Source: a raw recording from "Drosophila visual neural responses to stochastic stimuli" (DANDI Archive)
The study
The authors alter ion channel expression in single neuron types of the fruit fly motion-detection circuit and ask how the timing of excitatory and inhibitory inputs relates to the speed tuning of the direction-selective T4 and T5 cells. Neurons in the optic lobe of living flies are imaged by two-photon microscopy during visual stimulation.

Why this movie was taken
It is one of many recordings collected to measure response dynamics of individual cell types, with and without manipulation. This female Drosophila melanogaster carries RNAi against the potassium channel slowpoke in Tm3, an excitatory medulla input to T4. The single grey panel shows GCaMP6f in Tm3 axons (930 nm excitation), brighter when calcium rises. The clip is an arbitrary excerpt (raw frames 9051-9830 of 11577), 4 raw frames averaged per movie frame, about 0.31 s apart, 0 to 59.69 s, taking 13 Hz as the true rate (a header says 3 Hz). Averaging hides fast changes. It has 1 px smoothing, fixed contrast set for this movie alone, and apparently prior motion correction. Stimulus content and timing are not stored; stripes or uniform flicker are probably stray stimulus light. Scale and orientation are unknown. The clip may be uneventful.

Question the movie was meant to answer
How does calcium in Tm3 axons vary over time during visual stimulation when slowpoke is targeted by RNAi?

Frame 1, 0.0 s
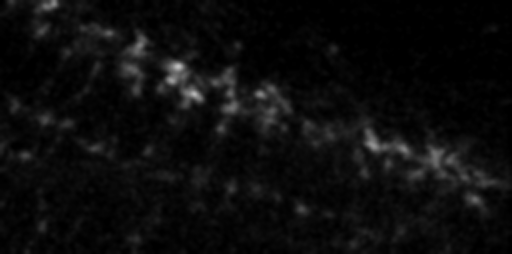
Tm3 neurons tile the fly's medulla, each carrying brightness increments from a small patch of visual space. In other work, L1, which light hyperpolarizes, releases glutamate onto Tm3 dendrites in layers M1 and M5, so brightening lowers that glutamate and Tm3 calcium rises. This ON response depends on glutamate-gated and GABA-gated chloride channels spread over several synapses, not on L1's inhibition of Tm3 alone [PMC6845231]. Calcium then enters Tm3 terminals and drives release, probably of acetylcholine, onto T4 dendrites in layer M10 [PMC5435463]. T4 compares this fast excitation with differently timed inputs from neighbouring columns to compute direction. Slowpoke is a potassium channel opened by calcium and depolarization together, so it normally helps end a response. Its knockdown might make Tm3 signals larger or slower, and so shift T4's speed tuning, although this clip has no control and knockdown strength is not shown.

Here the Tm3 terminals form a broken band of varicose clusters along a synaptic layer, plausibly M9/M10. A cluster need not equal a column, because Tm3 arbors span several columns and run between them in M10 [PMC5435463]. Fainter boutons and thin neurites beside the band may belong to another layer of the same arbors. Neighbouring clusters differ in GCaMP6f brightness, with two adjacent groups strongest. That could mean more calcium there, but also more indicator or better focus, so one frame cannot separate activity from resting level.

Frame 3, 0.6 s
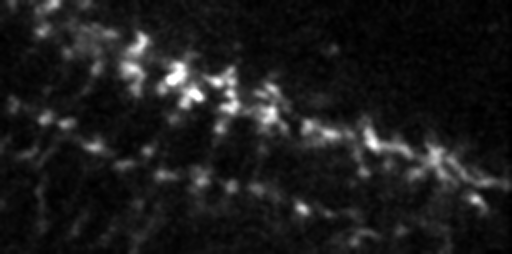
Tm3 neurons across the imaged columns raise their terminal calcium together over about 0.6 s. GCaMP6f brightens along the whole main band, already by 0.3 s in the two strongest clusters and then broadly in their neighbours. The second row of boutons, faint at first, becomes a clear chain, so the rise reaches both levels of the arbors. The spaces between terminals brighten much less, which argues against stray stimulus light as the main cause. A small focus shift could add to it, but most clusters keep their shape.

Such a shared rise suggests a common drive, probably a brightness increase covering many columns that depolarizes Tm3 and opens voltage-gated calcium channels in the boutons. The stimulus is not recorded, so this is a guess. The gradual climb blends calcium entry with GCaMP6f kinetics and frame averaging, so it cannot yet be credited to slowpoke loss. How the signal decays will be more informative, since slowpoke normally helps repolarize the cell.

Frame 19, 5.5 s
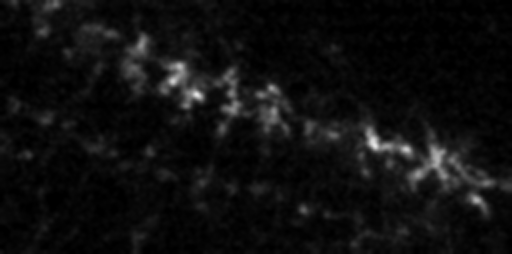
Tm3 terminals hold a raised but fluctuating calcium level for about 5 s, then lose most of it in a single 0.3 s step. GCaMP6f dips below half of its rise at 2.2 s, is back at its first peak in the leading clusters by 2.8 s, and stays high to about 3.7 s before easing. It then collapses along the main band and the second bouton row between 5.2 and 5.5 s. Calcium pumps and exchangers probably clear the boutons whenever depolarization weakens, while renewed excitation refills them. The full recovery after the 2.2 s dip means the plateau is probably fed by continuing input, so its length does not isolate a repolarization defect from slowpoke loss.

The ending is uneven. As the strongest clusters ease, terminals at the opposite end of the band climb further at 5.2 s; at 5.5 s they still keep about 40-50% of their response, while the strongest clusters keep less than 20% and the bouton row almost none. Columns could be receiving different local contrast, as retinotopic Tm3 cells would report. The rise at one end while the other falls makes a general focus change an unlikely explanation.

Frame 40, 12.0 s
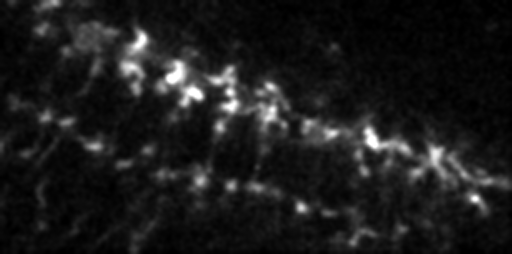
Tm3 terminals empty to their lowest calcium so far and stay low for about 4 s, then refill in a volley of surges. GCaMP6f fades along both bouton rows to a trough near 8.6 s. It jumps at 10.2-10.5 s to over half of the full response in the former leaders, falls back, jumps again at 11.4 s and reaches its full height at 12.0 s. The opposite end stayed bright at 5.5 s but has dimmed by 7.7 s, fitting columns that lose excitation at different times.

The trough probably reflects absent ON drive: without brightening, glutamatergic and GABAergic inhibition would hold Tm3 down while pumps clear calcium. The dark area beside the tissue also keeps a steady level during the trough and flickers during the volley, so stimulus light probably became constant and then varied again.

The former leaders respond to all three surges, whereas the branched opposite end responds weakly until the 12.0 s surge, when nearly every cluster joins. Different columns probably see different sequences of brightening, and acetylcholine release onto T4 should follow them. Thin neurites between the rows also brighten, supporting the idea that both belong to the same arbors.

The terminals can return to low calcium despite the RNAi, but slow fall and fast rises may simply follow the stimulus, so they do not reveal slowpoke's contribution.

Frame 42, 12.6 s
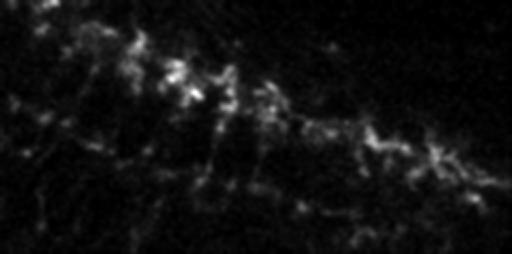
Tm3 terminals quickly lose the calcium gained in the surge. GCaMP6f is already lower along both rows at 12.3 s and falls further by 12.6 s, so the response is a brief transient rather than a new plateau. Probably the ON drive weakens, calcium channels close as the boutons repolarize, and pumps and exchangers outpace entry. Acetylcholine release onto T4 should fall with it.

This drop over about 0.6 s is near GCaMP6f's own decay time, so even with the RNAi, terminals can clear calcium about as fast as the indicator can report. That makes continuing input a likelier reason for the plateau before 5.2 s than a fixed clearance defect. A milder slowpoke effect could still hide beneath the indicator's kinetics.

The columns fall unequally. The leading clusters keep nearly half of their response, whereas the branched end, which outlasted them at 5.5 s, now keeps only about a quarter. That end therefore does not simply clear calcium more slowly, and local input better explains the difference. The second bouton row fades almost to its neurites, about as deeply as the branched end of the main band, so a separate clearance rate at that level is not needed to explain it here.

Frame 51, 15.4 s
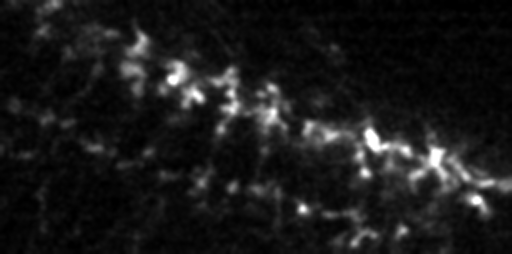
Tm3 neurons in one part of the array now respond much more strongly than the rest. Before this, terminals fluctuate at intermediate calcium rather than resting: GCaMP6f rises in nearly all clusters at 13.8 s, to about 60-80% of the full response, then falls by 14.5 s. At 14.8 s the branched end is close to its resting level while the former leaders still keep about 40% of their response. Within the next 0.6 s, calcium surges in the branched cluster and its neighbours, the strongest response there so far. The former leaders rise only modestly, and the far end of the band beyond them does not join.

The strongly active clusters keep their branching pattern as they brighten, so calcium entry explains this better than a focus shift. The nearby boutons of the second row light up too, while those beneath the far end stay dim, as expected if the same arbors span both levels. This strengthens the retinotopic reading raised at 5.5 s: probably a local brightness increase depolarizes these Tm3 cells, and acetylcholine release should rise mainly onto the T4 dendrites they contact.

Because columns carrying the same RNAi differ this much in timing, local visual input is a likelier cause than slowpoke loss, although uneven knockdown could alter amplitudes.

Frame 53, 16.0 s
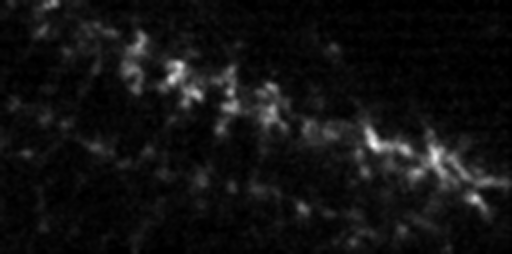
Tm3 terminals across the array now lose calcium, and the fall travels with the same order as before: the far end and former leaders first, the branched end last. By 15.7 s GCaMP6f is near its resting level at the far end, and by 16.0 s the former leaders have lost about two-thirds of the response they had at 15.4 s, whereas the branched cluster has lost about half of a much larger one. Probably ON drive ends everywhere, but later or from a higher calcium level in the branched columns, so the boutons repolarize and calcium extrusion outpaces entry. Acetylcholine release onto T4 should ease and briefly favour those columns, as at 5.5 s.

Clearance looks uneven within this region. Small boutons hanging below the band and those of the second row dim strongly, while the elongated bouton and the branched cluster stay brighter. Small boutons have more membrane per volume and could clear calcium faster, but the brightest clusters were clipped at their peak, which hides part of their fall.

As after the 12.0 s surge, the decline is near GCaMP6f's own speed, so this repeat again shows no gross clearance defect under slowpoke RNAi, though a subtle one remains possible.

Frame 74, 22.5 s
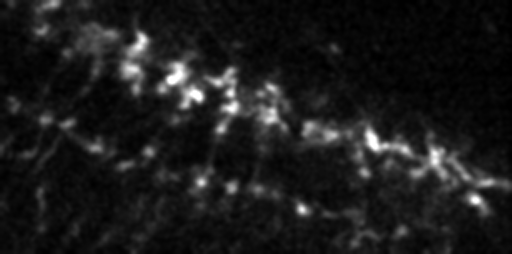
Tm3 terminals rest at low calcium for about 3 s, then recharge in three separate surges. GCaMP6f is low along both rows from about 17.5 to 19.7 s. It surges at 20.0-20.3 s in nearly every cluster, falls back by 20.6-20.9 s, rises again at 21.2 s, dips at 22.2 s and reaches its highest level of the interval at 22.5 s. Probably a series of brightenings depolarizes the cells, with lapses of a few hundred milliseconds in which pumps and exchangers lower bouton calcium; acetylcholine release onto T4 should pulse with it.

The columns weight these surges differently. The far end beyond the former leaders is strongest at 21.2 s, when the elongated bouton at the branched end reaches only about 30% of its full response. At 22.5 s nearly all clusters are strong. This fits local differences in drive. The renewed activity begins about 10 s after that at 10.2 s, which itself began about 10 s after the first rise, so a repeating stimulus period is likely.

Fine neurites now visibly link main-band clusters to second-row boutons, strengthening the view that both belong to the same arbors. Between surges the branched end falls almost to rest within about 0.3 s, which again shows no gross clearance failure under slowpoke RNAi. The shallower dips elsewhere could reflect closely spaced input or modestly slowed repolarization.

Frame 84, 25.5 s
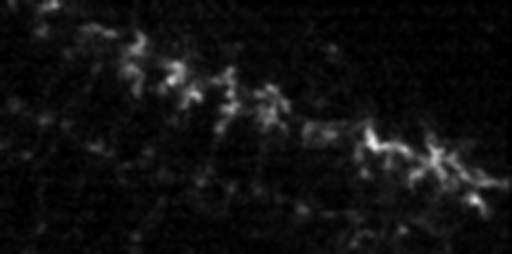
Tm3 terminals hold most of their raised calcium for about 2.4 s, then lose much of it within 0.6 s. GCaMP6f dips to roughly half of its response by 23.4-23.7 s, regains its 22.5 s level in much of the main band at 24.0 s and is still high at 24.9 s, before falling steeply by 25.5 s. Sustained or repeated ON drive probably balances extrusion until input weakens and calcium channels close. The abrupt end suggests that the plateau reflects input more than a fixed clearance defect under slowpoke RNAi, though slowed repolarization could still have prolonged it.

The final fall is uneven: by 25.5 s the former leaders keep only about 10% of their response, whereas the branched cluster and elongated bouton keep more than half, so acetylcholine release probably now favours T4 dendrites in those columns. The same order appeared near 5.5 and 15.7 s, about 10 and 20 s earlier, which supports local input that repeats.

Second-row boutons fade earlier and recover less than the main band, which suggests weaker calcium entry or faster extrusion at that arbor level, or arbors serving other columns.

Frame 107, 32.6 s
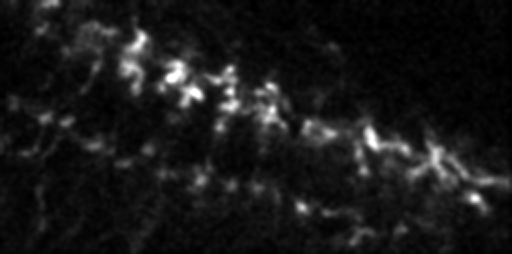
Tm3 terminals empty within a second, rest at low calcium for over 3 s, then recharge in two steps. GCaMP6f reaches its low in the former leaders by 26.2 s, shows only small ripples after that and stays low to about 29.5 s. It surges by 30.2 s, falls back by 31.1 s, then climbs from 31.4 to 32.6 s, highest in the main band at the end. Probably ON drive lapses long enough for pumps and exchangers to hold bouton calcium down, then brightenings reopen calcium channels and renew acetylcholine release onto T4.

The former leaders respond to both steps, whereas the elongated bouton brightens little in the first, returns to rest at 31.1 s and becomes strong only in the second, again suggesting column-specific input. Second-row boutons beneath the far end do the reverse: they peak at 30.2 s and do not surpass this at 32.6 s, while those nearer the branched end gain further. That row can clearly recharge, so its weak recovery before 25.5 s need not mean weak calcium entry; local drive or adaptation could explain it.

Activity again returns about 10 s after the previous onset, with about 5 s of raised calcium followed by nearly 5 s of rest. This points to input-driven timing, with slowpoke's contribution still unresolved.

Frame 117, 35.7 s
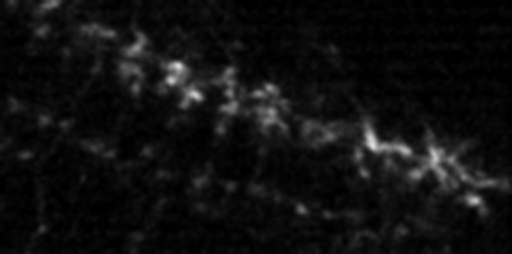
Tm3 terminals again hold raised calcium for about 2.5 s, then lose much of it within 0.6 s, in a set order. GCaMP6f eases by 33.2 s, stays fairly high through 34.2 s, dips at 34.8 s and rebounds in both rows at 35.1 s. At 35.4 s the former leaders are already falling while the elongated bouton and branched cluster climb to their highest level since 32.6 s; by 35.7 s all fall steeply. Brief renewed ON drive probably reopens calcium channels once more, ends first in the leaders' columns, and then lets extrusion win as acetylcholine release declines.

As at 25.5 s, the branched end stays brighter as the plateau ends. Because it rises while the leaders fall, resting fluorescence alone cannot explain the difference, and most clusters keep their shape, so focus explains little of it. The recharge, plateau and uneven fall recur about 10 s after the previous sequence, supporting a repeating stimulus with local structure, although slower clearance or weaker knockdown at that end could add to it.

The rapid final loss again argues against a gross clearance defect under slowpoke RNAi, but without a control it cannot show whether the plateau is prolonged.

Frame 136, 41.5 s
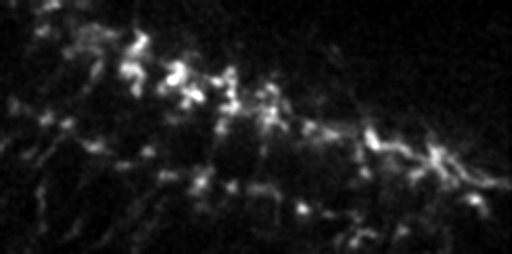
Tm3 terminals rest at low calcium for almost 4 s, then recharge strongly in two surges. GCaMP6f is already near its low by 36.0 s in the former leaders and by 36.6 s at the branched end, and stays there until 39.7 s. It surges at 40.3-40.6 s in the leaders, the clusters flanking them and the far-end second row, falls back at 40.9 s, then rises again to a full, widespread peak by 41.5 s. The elongated bouton and branched cluster respond weakly to the first surge, are nearly at rest at 40.9 s and join fully only in the second, together with the whole second row. Probably renewed ON drive reaches the leaders' columns first or more strongly, so acetylcholine release onto T4 should rise there before becoming widespread.

The cluster beside the leaders was dim during the low yet brightens greatly, so the pattern is not just resting indicator level. The branched end loses its 35.7 s advantage within about a second, which leaves little room for a much slower clearance there.

This recharge begins about 10 s after the last, as did the earlier ones, which strengthens the case for a repeating stimulus. The low state again shows no gross clearance failure under slowpoke RNAi.

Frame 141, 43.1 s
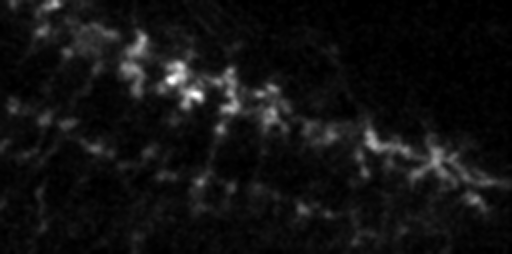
Tm3 terminals give up much of their latest calcium surge in about 1.6 s, most completely at the branched end. GCaMP6f still holds at 41.8 s, drops along both rows by 42.2 s, recovers partly at 42.5 s, then fades further. By 43.1 s the former leaders keep about half of their response, the elongated bouton and branched cluster only about 20%, while the far end beyond the leaders has begun to refill. Probably ON drive weakens in most columns, calcium channels close and extrusion gains, and new drive already reaches the far columns; acetylcholine release onto T4 should shift accordingly.

Near 22.5 and 32.6 s the terminals were climbing to a peak at this point of the roughly 10 s cycle, whereas here they decline. The onsets repeat, then, but the fluctuations within each active period do not, as expected if the stimulus itself varies from one presentation to the next.

The branched end dims most here, unlike at 25.5 and 35.7 s, so that end does not simply clear calcium more slowly. Second-row boutons fade about as much as the main band near them, with the neurite joining one to the main band still traceable. Slowpoke's role remains unresolved.

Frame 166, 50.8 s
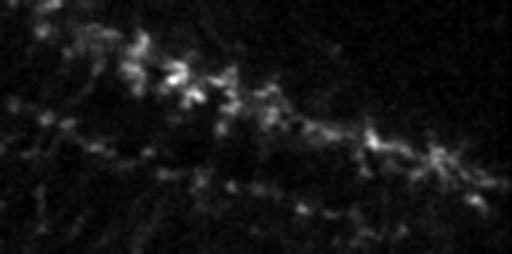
Tm3 terminals recharge strongly, empty abruptly, rest for about 4 s and begin to refill. GCaMP6f surges along both rows at 43.7 s and again at 44.3 s, then eases. At 45.2-45.5 s the former leaders keep declining while the elongated bouton climbs again to near its peak; between 45.5 and 45.8 s every cluster drops, and by 46.2 s nearly all are at rest. They stay low, with small ripples, until 49.8 s. Calcium then jumps at 50.2 s, slips back at 50.5 s and rises again by 50.8 s, most in the leaders and the far end beyond them. Probably ON drive ends earlier in the leaders' columns, so acetylcholine release onto T4 briefly favours the branched end until extrusion wins everywhere.

The branched end has now been relatively favoured near 5.5, 15.7, 25.5, 35.7 and 45.5 s, each time as the active period ends, and the new rise again follows the last onset by about 10 s. So the onset and the ending recur while the surges between them vary.

Such timing probably comes from the visual stimulus. The boutons reach rest about 0.7 s after their last raised level, which shows that terminals can clear calcium under slowpoke RNAi but cannot rule out modest slowing.

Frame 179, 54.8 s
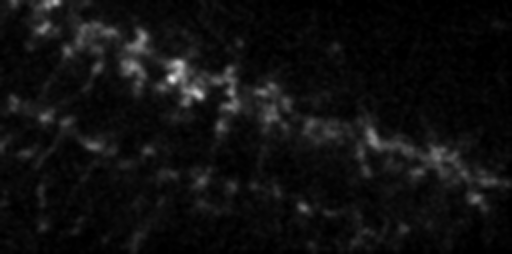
Tm3 terminals complete the recharge begun at 50.2 s, hold it briefly, then lose it column by column. GCaMP6f rises across both rows by 51.4 s and stays high at 52.0 s, including in the elongated bouton and the small boutons hanging below it. The branched end then runs down to its resting level by 53.5 s. The far end beyond the former leaders and the second-row boutons beneath it instead surge at 53.2 s, and the leaders keep intermediate calcium until 54.2 s. At 54.5 s nearly all clusters are low, and by 54.8 s the far end is already refilling while the branched end stays at rest. Probably ON drive balances extrusion for about a second, lapses first in the branched columns, and continues in brief pulses for the far ones, so acetylcholine release onto T4 should shift toward that end.

The first surge and short hold resemble the start of the previous cycle, about 10 s earlier, but the widespread second surge seen at 43.7-44.3 s has no equal here before 54.8 s. A stimulus that varies between cycles explains this best, because other columns still respond strongly at 53.2 s; general adaptation would weaken them too.

Slowpoke's effect remains unresolved.

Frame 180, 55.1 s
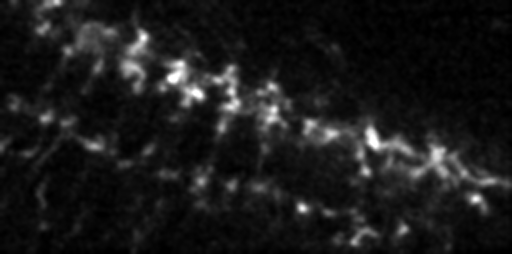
Tm3 terminals recharge across the whole array within about 0.3 s. The largest jump is at the branched end, where GCaMP6f goes from rest to a full response in the elongated bouton, the branched cluster, the small boutons hanging below them and the nearby second-row boutons. The far end of both rows, already rising at 54.8 s, also climbs to one of its strongest responses, and the former leaders and their flanks reach about three-quarters or more of theirs. Probably a widespread brightening depolarizes nearly all these Tm3 cells and opens calcium channels at both arbor levels, so acetylcholine release onto T4 should rise broadly.

This differs from 15.4 s, about four 10 s cycles earlier, when the branched end surged but the far end did not join. The branched end is again strongly driven late in the active period, but the rest of the array now shares the event, consistent with a stimulus that differs between cycles.

Clusters keep their shape and the boutons gain far more than the spaces between them, which favours calcium entry over a focus shift. So rapid an onset says little about slowpoke, whose loss should show mainly in how the response ends.

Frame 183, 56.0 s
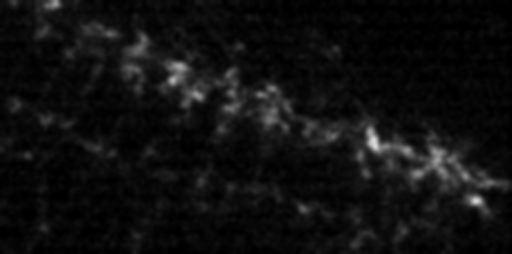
Tm3 terminals now empty, but not in step. GCaMP6f falls steadily from 55.1 s in the former leaders and at the far end of the band, while the elongated bouton and the centre of the branched cluster brighten further at 55.4 s before declining by 56.0 s. Probably ON drive ends first in the leaders' columns and lasts about 0.3 s longer at the branched end, so acetylcholine release onto T4 should decline in that order. Clusters keep their shapes, so focus explains little of this.

Second-row boutons near the branched end already dim at 55.4 s while the main band above them still gains, and they almost vanish by 56.0 s. If both belong to the same arbors, the two levels probably differ in calcium entry or extrusion; slanted arbors serving other columns could also explain it.

The leaders lose much of their signal within 0.9 s, again showing no gross clearance defect under slowpoke RNAi, though modest slowing could still be hidden.

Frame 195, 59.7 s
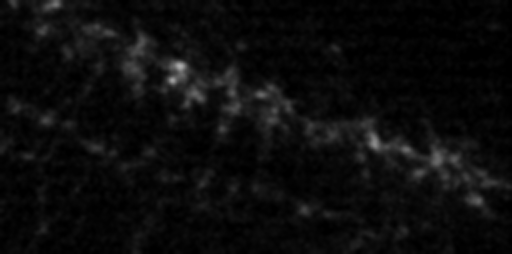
Tm3 terminals finish emptying and then rest at low calcium, with no new surge. At the branched end GCaMP6f falls from 56.0 s to its usual resting level by 56.9 s; the elongated bouton and the small bouton hanging below the band clearly lose signal. The former leaders, already low, change little. A small ripple near 57.2-57.5 s follows in several clusters, after which calcium only fluctuates around the resting level to 59.7 s. Probably ON drive has lapsed, so calcium extrusion dominates and acetylcholine release onto T4 settles to a low level.

The final loss at the branched end takes about 1.5 s from its 55.4 s peak, longer than GCaMP6f's own decay. Residual calcium, weak continuing input or slightly slowed repolarization under slowpoke RNAi could each contribute. The ripple comes after calcium has already reached rest, so it fits weak or spontaneous input better than slow clearance.

The dark area beside the tissue again holds a steady level, as in the earlier lows and unlike the active periods, which supports stimulus-driven timing. The leaders still stand out in this quiet state, probably partly through higher resting calcium or more indicator. Without a control or stimulus record, slowpoke's contribution remains unresolved.

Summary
Tm3 neurons carry brightness increments to T4. In other work, light lowers L1's glutamate release and Tm3 calcium rises, through glutamatergic and GABAergic inhibition spread over several synapses [PMC6845231]; calcium then drives release, probably of acetylcholine, onto T4 dendrites [PMC5435463]. Slowpoke normally helps end such responses. Here the terminals alternated between about 5 s of raised, fluctuating calcium and nearly 5 s of rest. Active periods began near 0.3, 10.2, 20.0, 30.2, 40.3 and 50.2 s and ended near 5.5, 15.7, 25.2, 35.5, 45.7 and 55.7 s. Within them, GCaMP6f rose in several surges that differed from cycle to cycle. The dark area beside the tissue flickered in active periods and held steady at rest, so visual stimulation probably set this rhythm, while pumps and exchangers cleared calcium as drive lapsed. Both bouton rows took part. Columns weighted the surges differently: the far end was favoured at 53.2 s, the branched end at 15.4 s, and nearly all joined at 12.0, 22.5, 41.5 and 55.1 s. Release onto T4 probably shifted across the array accordingly.

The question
The movie answers this partly. Under slowpoke RNAi, Tm3 terminal calcium follows a 10 s cycle of activity and rest: compare the low states at 0.0 and 59.7 s with the raised states at 32.6 and 51.4 s. Surges rise in about 0.3-0.6 s. When an active period ends, about three-quarters of the signal is lost within 0.6 s, near GCaMP6f's own limit, and a residue of about 10-15% fades over about 2 s. One clip from a fly with no manipulation listed shows the same alternation and no clearly faster fall; two other slowpoke-RNAi clips fall similarly. This argues against gross clearance failure. The movie cannot show what slowpoke loss changes: a matched control with the same stimulus, a knockdown measurement and a stimulus record are missing, averaging blurs kinetics, and clipping hides some peaks.

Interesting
1. The branched end is the last to fall at the end of every active period (near 5.5, 15.7, 25.5, 35.7, 45.5 and 55.7 s), sometimes rising while the former leaders decline. It empties faster than the leaders at 12.6 and 43.1 s, so fixed slow clearance is unlikely. Retinotopic input is likely (moderate confidence), perhaps the stimulus giving way to a steady background; uneven knockdown could contribute. Map each cluster's receptive field, then compare responses to uniform flashes.

2. The second bouton row often fades before the main band (25.5 and 55.4 s), though visible neurites link some boutons across rows. The two levels may differ in calcium channels, extrusion or buffering, giving layer-specific output. Confidence is low: at 12.6 and 43.1 s the row fell no further than the nearby main band, and dimness, slanted arbors or a more dendritic layer could mimic a difference. Label single Tm3 cells and image both levels volumetrically alongside a stable red marker.

3. Onset and ending of activity repeat every 10 s, but the surges between them hardly match from cycle to cycle. The terminals are probably following a stimulus that varies (moderate confidence); changing adaptation or arousal could add to this. Repeat one identical stochastic sequence in control and RNAi flies and compare the reliability and decay of the responses, with voltage imaging.

